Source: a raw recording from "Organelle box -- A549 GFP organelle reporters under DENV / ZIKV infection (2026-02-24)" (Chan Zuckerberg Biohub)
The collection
Live A549 human lung adenocarcinoma cells, each well carrying one GFP-tagged organelle marker, were filmed in 3D every 6 hours on a spinning-disk confocal under four conditions: two uninfected wells, one with dengue virus and one with Zika virus. For this marker there are 18 uninfected, 8 dengue and 9 Zika fields; fields of one well may overlap and are not independent replicates.

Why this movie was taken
It is one uninfected control field, from well B1, to compare with the infected wells. No virus was added. Left panel: GFP-tagged MAP4, a marker for microtubules, as the archive's maximum projection, which may not span the cells' whole depth. Right panel: label-free phase of the same field, one plane. No channel marks infection or nuclei; the machine-predicted channels are not shown. There are only 4 frames, at 0, 6, 12 and 18 h after the first frame, which came a few hours after virus was added to the infected wells. Scale 0.352 µm per pixel. Fluorescence is shown with fixed contrast and gamma 0.7, and the brightest parts can saturate. Bleaching, drift and focus are not corrected. Cells can move, divide or detach unseen between frames.

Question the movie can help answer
What do the MAP4 signal and the shape, number and arrangement of uninfected cells look like over 18 h, and does anything change?

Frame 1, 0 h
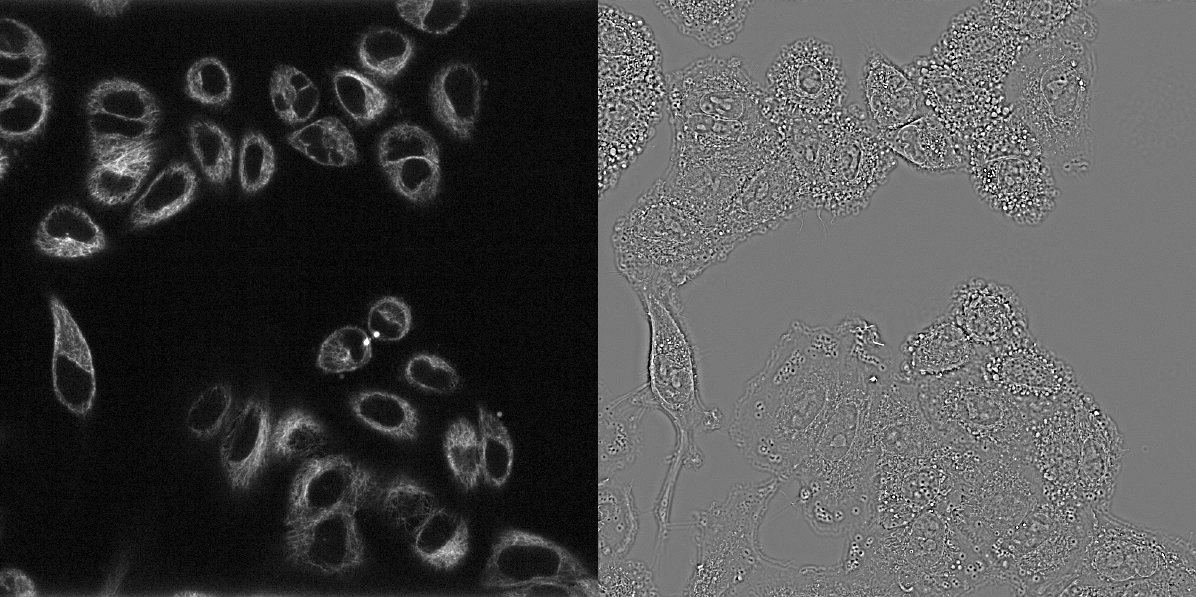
These A549 cells, an epithelial line from a lung adenocarcinoma, grow as adherent islands and carry GFP on MAP4, a protein that binds along microtubules and stabilises them. Microtubules are dynamic tracks that position organelles, carry vesicles and are rebuilt into a spindle at division. Dengue and Zika viruses replicate on perinuclear ER membranes and are reported elsewhere to rearrange the cytoskeleton around them (PMC8699624). This virus-free field shows how much the array varies and changes without infection.

The cells are mostly in interphase: MAP4 marks a filament meshwork packed around dark nuclei that exclude it. Phase shows two islands, separated by bare substrate, whose cytoplasm spreads well beyond the MAP4 rings, so the projection probably misses the thin basal margins. Some cells concentrate MAP4 on one side of the nucleus, perhaps near the centrosome. An elongated cell beside the gap aligns its filaments along its tapering body, with the nucleus at the other end. Two small, rounded neighbours have intense paired spots between them, most likely the microtubule bundles flanking a midbody, so they are probably daughters finishing cytokinesis. A few dark interiors are crossed by MAP4-lined partitions. In one of them phase outlines two nuclei, each with nucleoli, so it is a binucleate cell or two tightly abutting cells; smaller, irregular holes in others could be lobed nuclei or vacuoles. The population therefore looks attached and proliferating.

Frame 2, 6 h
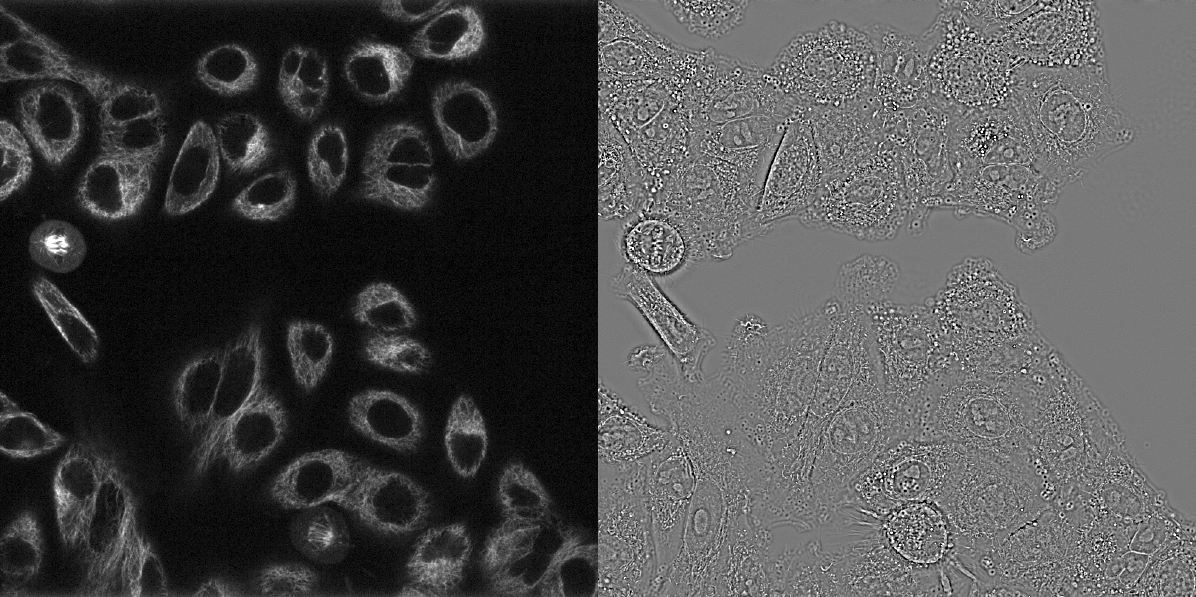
Two cells are now in mitosis and have taken their interphase microtubule arrays apart to build spindles, so this virus-free population is actively cycling. Each has rounded up, and MAP4 is concentrated on a compact fibre bundle within a diffuse haze. The haze fits free MAP4; elsewhere, mitotic phosphorylation by CDK1 is reported to weaken its microtubule binding (reviewed in PMC7479186). In the cell beside the gap, phase shows a single band across the spindle fibres, and MAP4 is excluded at the band's two ends. This fits chromosomes gathered on a metaphase plate. The cell probably arose from the polarised cell seen there earlier. The other keeps thin retraction fibres to the substrate, and its fainter spindle may reflect depth or expression.

The paired midbody spots are gone, and two neighbours nearby, probably the daughters, have interphase meshworks. The elongated cell has withdrawn its long tail, while the lower island has spread into the gap. Broad cells with long, splayed filaments now occupy ground below the elongated cell where MAP4 was almost absent before, so immigration as well as division is filling the field; cells now cover about 75% of it, up from about 62%. MAP4 partitions persist in several interiors, and phase shows a nucleus with its own outline on each side of two of them. That favours binucleate cells or tightly abutting neighbours over folds or passing vacuoles.

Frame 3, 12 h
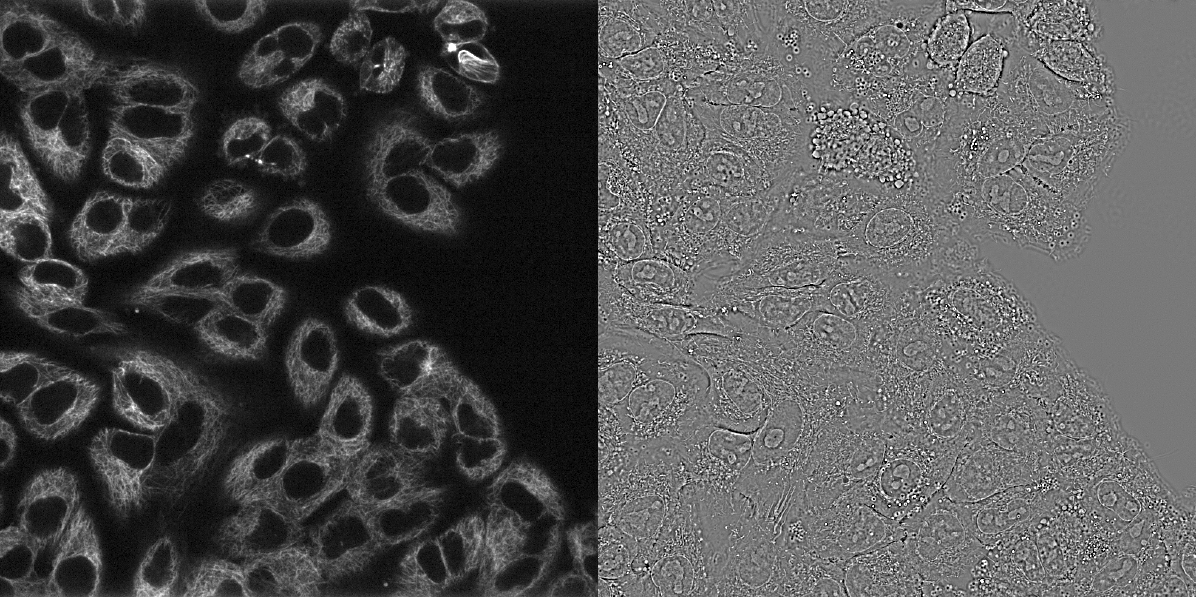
The two islands have joined across most of the gap, through spreading and crawling, with division adding cells. Phase now shows continuous cytoplasm where there was bare substrate, which remains only beyond the outer edge, and cells cover about 85% of the field. Clearly more MAP4-ringed cells are in view, though some may have moved in. Several newcomers to the former gap carry filaments bundled along tapering ends, as in migrating or stretched cells.

Neither earlier spindle remains. Both cells have probably divided and rebuilt interphase meshworks, but 6 h is too long to trace their daughters. Newer divisions are finishing: in the upper island, bright MAP4 spots lie between two sets of small paired cells, consistent with midbodies. Over one pair, phase shows large refractile globules, most conspicuous around the rim. They may be surface blebs, which elsewhere accompany cytokinesis and cell spreading as well as apoptosis (PMC6391022), or peripheral granules. The pair's filaments look intact, so the globules alone do not indicate death. In the other pair, one member has unusually thick, curved bundles beside the bright spot. Its compact shape so soon after division is a likely reason, though high MAP4 expression could contribute.

Several MAP4 partitions again run between two nuclei outlined in phase. In one such pair the filaments converge on a bright focus at the foot of the partition, as if both nuclei shared one array, which hints at a binucleate cell.

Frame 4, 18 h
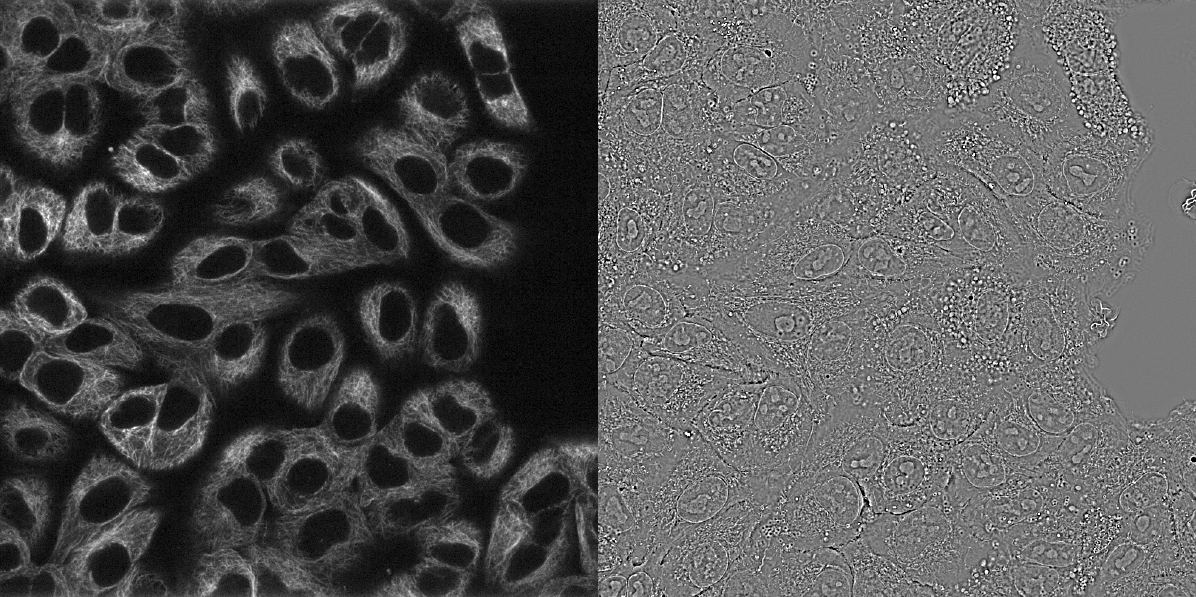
The joined sheet is still advancing over bare substrate while its cells keep intact interphase arrays, so 18 h without virus brings growth and rearrangement but no general microtubule collapse. Cells now cover about 90% of the field. Phase shows cytoplasm filling the notch left between the islands, with an irregular, ruffled margin beyond the MAP4-ringed cell bodies. MAP4 meshworks fill nearly half of the covered ground, against about a quarter at 0 h, at unchanged brightness; flatter cells or a shift in the imaged depth could explain this. In the interior, a broad cell now aligns long filaments along its axis, perhaps because it is stretched or crawling among neighbours.

No spindle or bright paired midbody spots are evident. The pairs seen earlier have probably completed abscission, and this lull in a small field does not show that cycling has stopped. The unusually thick, curved bundles are also no longer apparent. Close to where that pair lay, two nuclei with ordinary meshworks sit either side of a straight boundary, so these may be the same daughters re-spread, or the cell moved away.

Several two-nucleus profiles persist, with MAP4-lined partitions between nuclei that phase outlines separately. In one, filaments still converge on a focus at the foot of the partition, which fits a binucleate cell sharing one array; others may be tightly abutting neighbours. Cells near the margin that look rich in granules or blebs retain filament meshworks, again arguing against that appearance alone marking death.

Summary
Microtubules in these A549 cells form an interphase meshwork around each nucleus that is taken apart and rebuilt as a spindle at division, and MAP4 binding makes both states visible. At 0 h two islands, separated by bare substrate, held mostly interphase cells, and bright paired spots between two small neighbours suggested late cytokinesis. By 6 h those spots were gone, two rounded cells had spindles within a diffuse MAP4 haze, one of them most likely in metaphase, and the lower island had spread into the gap while other cells moved into view. By 12 h the islands had joined across most of the gap, both spindles were gone, and new midbody-like spots lay between small paired cells. By 18 h cytoplasm filled the remaining notch and the outer margin had advanced. Some cells in the former gap aligned their filaments along their long axis. Cell cover rose from about 62% to 90% of the field, and MAP4-ringed cells from roughly 35 to roughly 60 by eye, counting those cut by the edge, probably through division plus movement into view. Most cells kept intact meshworks throughout.

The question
Partly answered. All four frames show the normal MAP4 pattern: filament meshworks around dark nuclei, sometimes concentrated on one side or aligned along elongated cells. Spindles at 6 h and midbody-like spots at 0 and 12 h add variation that should not be mistaken for infection. The clearest change is population growth and gap closure. The share of covered ground with visible MAP4 also rose, from about a quarter to nearly half, while brightness within the meshwork stayed level; flatter cells or a shift in imaged depth could cause this. No general collapse, loss or lasting bundling of the MAP4 array is visible. Two other uninfected fields, one from each control well, also gained cover (55 to 74% and 58 to 86%). The one from the other control well held four mitotic figures at 18 h, so the lull here is probably chance. Six-hour gaps prevent lineage tracing and division timing, and the projection may miss thin basal margins. One field cannot represent the well, nor show what either virus does.

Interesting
1. Paired nuclei separated by MAP4-lined partitions recur from 0 h, and several are clear at 18 h. Phase outlines each nucleus separately in several, making folds unlikely there. They could be binucleate cells from failed cytokinesis or abutting daughters; one pair whose filaments share a focus at 12 and 18 h hints at the former. Confidence is high that some profiles contain two nuclei and low on origin. Nuclear and membrane dyes with imaging every 5–10 min would separate these.

2. One small cell at 12 h had thick, curved MAP4 bundles not seen at 18 h. It shared a bright midbody-like spot with a neighbour, so it was probably a recent daughter, and post-mitotic compaction is the leading explanation; high MAP4 expression or stress remain possible. Confidence is high in the bundles, low in the cause and in their reversal, since the cell may have left. Tubulin and acetylated-tubulin staining against GFP level, with faster imaging, would test this.

3. Some cells, several near the margin and one probable daughter pair, are packed or rimmed with phase-refractile globules yet keep MAP4 filaments. They could be surface blebs, lipid droplets, lysosomes or lamellar bodies, which are reported in A549 cells after long culture, with similar organelles induced by ABCA3 overexpression (PMC7846596). Confidence is moderate in the heterogeneity, low in identity. Membrane, lipid, lysosome and viability dyes, tracked per cell, would help.

